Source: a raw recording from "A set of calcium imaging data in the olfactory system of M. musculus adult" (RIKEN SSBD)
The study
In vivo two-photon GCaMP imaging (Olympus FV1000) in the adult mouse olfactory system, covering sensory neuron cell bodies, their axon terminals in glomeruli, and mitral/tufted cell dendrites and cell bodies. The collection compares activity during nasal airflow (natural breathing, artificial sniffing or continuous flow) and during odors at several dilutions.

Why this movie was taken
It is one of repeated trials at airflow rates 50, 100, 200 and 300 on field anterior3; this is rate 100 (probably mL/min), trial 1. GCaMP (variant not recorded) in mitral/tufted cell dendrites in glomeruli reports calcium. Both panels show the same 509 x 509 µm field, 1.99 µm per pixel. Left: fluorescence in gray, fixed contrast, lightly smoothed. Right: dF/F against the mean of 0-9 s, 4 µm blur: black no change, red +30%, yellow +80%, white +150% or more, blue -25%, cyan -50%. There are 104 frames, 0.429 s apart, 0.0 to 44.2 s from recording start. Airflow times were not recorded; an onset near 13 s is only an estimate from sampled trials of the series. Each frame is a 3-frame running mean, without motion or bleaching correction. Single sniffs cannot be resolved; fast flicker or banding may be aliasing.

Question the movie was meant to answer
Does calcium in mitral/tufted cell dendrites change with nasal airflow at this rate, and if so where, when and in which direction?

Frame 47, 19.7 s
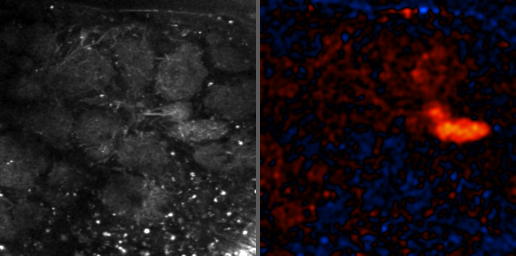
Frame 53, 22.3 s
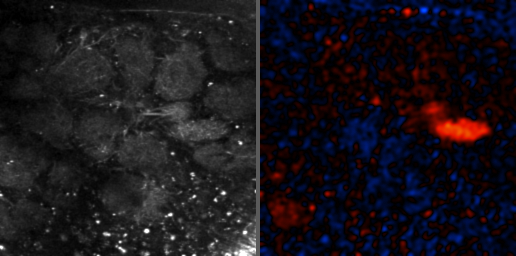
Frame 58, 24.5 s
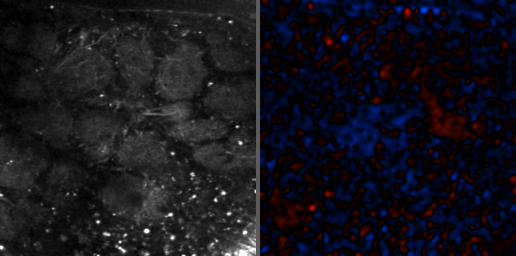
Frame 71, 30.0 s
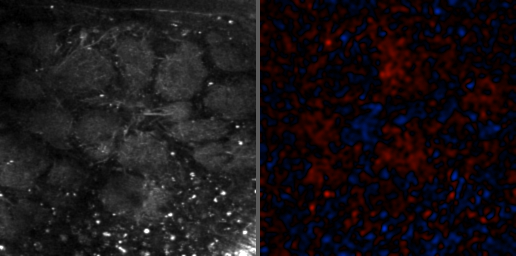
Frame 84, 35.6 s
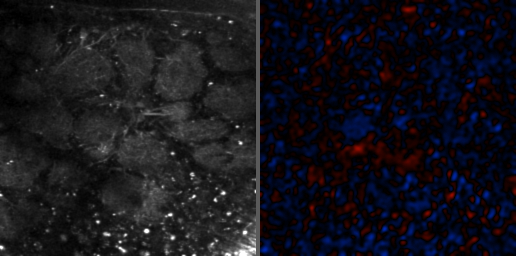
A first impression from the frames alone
Late post-stimulus rises fall mainly in the glomeruli that airflow excited least. Seen: from about 26 s a few glomeruli rise by roughly 4-7%. Most of them were the dimmest responders in the 13.7-15.0 s maps. Strong responders (leading pair, central and edge glomeruli) are flat or below baseline at this time. One moderate responder also rises faintly at 30 s, so the inverse relation is incomplete. Established: interglomerular inhibitory circuits can restrain weakly driven glomeruli. Inference: airflow may have held these tufts under lateral inhibition, and the late rise may be release or rebound. Alternatively, input from natural breathing returns to a different receptor set. The earlier notes described these rises but did not link them to weak onset responses.

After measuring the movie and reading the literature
Some dim glomeruli brighten after airflow apparently ends
In one field of a mouse's smell centre, one processing unit brightened in six of six recordings shortly after an airstream through the nose appears to have ended, and a few other weakly driven units did so in most recordings; why is not known.

What is missing comes first: flow times and breathing were not recorded, no blank trial was available, all six movies show one field, and only one flow duration seems to have been used. Cause and mechanism are therefore untested.

The first reader saw a few dim glomeruli brighten late and proposed that those excited least rise most, perhaps through release of lateral inhibition. The brightening is real. Glomerulus J, lower left, stood 11 to 23% above baseline at 26-32 s in six of six movies. The glomeruli B and I rose in five of six each, failing at rate 300. At rates 200 and 300 B was still more active during flow than afterwards, so a new rise there is not shown. Drift, gamma and registration do not produce J's rise, and bright debris does not share it.

Onset strength and late level were negatively ranked in six of six movies, significantly in five (rho -0.28 to -0.73). Without the four risers only two of six remain significant. Part of the slope comes from strong glomeruli settling below baseline. The weakest glomerulus, M, rises clearly in one of six. So this is a tendency, not a rule.

Sustained responders fall together at 24.0-24.5 s in the five movies at rates 100 to 300, which I infer is flow-off. J begins to rise at 24.5-25.3 s at rates 50 and 100, but at 26-27 s at 200 and 300. The rate-50 movie has no usable fall, so its flow-off is assumed. A fixed delay from onset cannot be excluded.

With strong neighbours masked, J is dimmer in change than its surround at onset in six of six movies, so its onset signal may be scattered light. Yet at rates 50 and 100 it lies 5-6% above its surround during late flow (four of four), so it is not purely OFF; at 200 and 300 it lies below, as inhibition would predict.

Simple release by active neighbours fits poorly at rate 50: the strong group averaged -1.9% by 20-23.5 s, yet J rose to 33% afterwards. This is one movie, and one strong glomerulus was still at +9%. I dips below baseline before rising at rates 50 and 100, so rebound remains plausible there. Changed sensory input at flow-off is slightly more likely for J, by judgement.

The nearest paper opened, PMC3578271, describes odour-OFF responses in 2% of responding glomerular regions, and rebound after inhibition. PMC8059884 finds little evidence for lateral suppression of these tufts. What is left as new is an event of the same kind after airflow, in mitral/tufted dendrites, in one glomerulus across four rates. The likely source paper and a 2017 airflow paper were unreadable, so this may already be in print.

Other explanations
1. Release from interglomerular inhibition (first reader). For: rank tendency; I sits 1-5% below baseline at 18-24 s at rates 50 and 100 (4 of 4 movies), then rises; J is below its surround at 18-23.5 s at rates 200 and 300, and J's rise starts later there. Against: M, the weakest, rises clearly in 1 of 6; B, not below baseline at 18-24 s, rises; J is above its surround during flow in 4 of 4 movies at 50 and 100; rate-50 dissociation (one movie). Interneurons were not imaged, so this stays open.
2. Return of other sensory input. For: glomerulus-specific; no evident scaling of J with rate (one to three movies per rate). Against: pre-flow baseline should include ordinary breathing, so an overshoot needs washout or deprivation. Breathing was not recorded.
3. Mechanosensory OFF response of sensory neurons: possible, untested; terminals of this field not imaged.
4. Delayed response to flow onset: not excluded, single duration.
5. Focus, drift or scattered light, about 0.05 for J. Scattered light does shape J's onset value and may hide the start of its rise at 200 and 300. Axial motion cannot be measured, but would have to affect glomerulus outlines selectively in six movies.
6. Correlation produced partly by strong responders settling below baseline (indicator, blood volume, bleaching): likely a contributor.
7. Spontaneous fluctuation: unlikely for J, same place and time in 6 of 6.

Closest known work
PMC3578271 (opened), nearest: OFF responses to odour offset in juxtaglomerular cells and in 2% of 91 responding glomerular regions, shown with several stimulus durations; 4 of 7 odour-inhibited neurons showed rebound firing. Same: transient calcium rise after the stimulus in a minority of glomeruli. Differs: odour, dye-loaded mixed neuropil, durations varied. Left as new: the same kind of event after airflow, in M/T dendrites, repeated in one glomerulus at four flow rates, with a tendency towards weakly driven glomeruli.
PMC8059884 (opened): glutamate and calcium in M/T tufts; suppressed calcium nearly always accompanied by suppressed glutamate, little evidence for lateral inhibition; clean-air inhalation occasionally lowers glutamate. Differs: odours; passages read describe no airflow-offset rise. It also reports suppression more often in calcium than glutamate in anesthetized mice, which leaves room for inhibition.
PMC12506969 (opened): airflow discrimination and the bulb's inhibitory network; no airflow-OFF M/T glomeruli in passages read.
PMC3027679 (opened): nasal flow rate and rat bulb odour responses; no match for offset terms.
PMC11908152 (opened): M/T glomerular odour responses and normalization; no match for offset or rebound.
PMC8691435 (opened): honey bee responses to clean air pulses; only references matched.
PMC5719977 (opened): background odours and mitral cells; no offset response in passages read.
PMC6367436 (not opened, abstract opening): lateral inhibition scarce.
PMC6596515 (Wu et al. 2017, airflow patterns in the bulb): not in the open collection, unread.

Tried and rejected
Drift: at most 0.35 px; J's rise is the same without registration. Gamma inversion: without it J still rises 8.8-18.0%. Debris reference: no late rise. Late map across the field: J exceeds the 99th percentile in every movie; that map includes J itself, so it is not an independent null. Surround subtraction: my first ring included strong neighbours K and F, so I masked these and repeated it; J's late rise survives in 6 of 6. After ring subtraction B's late rise is +0.4 to +4.6 and I's +0.1 to +3.6, near zero at rate 300 for both and only about 1 for I at 100_2 and 200_1. Pre-flow control for the correlation: no consistent sign (-0.16 to +0.51), though +0.51 in 100_4 shows how variable it is. Removing J, B, I, E weakens the correlation. Could the display have made it? The 3-frame running mean blurs timing by about 0.4 s but cannot create an increase of 5-8 s; F0 normalisation can shift a level but not create a transient; scattered light from neighbours falls when J rises. Could not be run: second flow duration, blank trial, breathing, GABA block, terminals, axial motion.

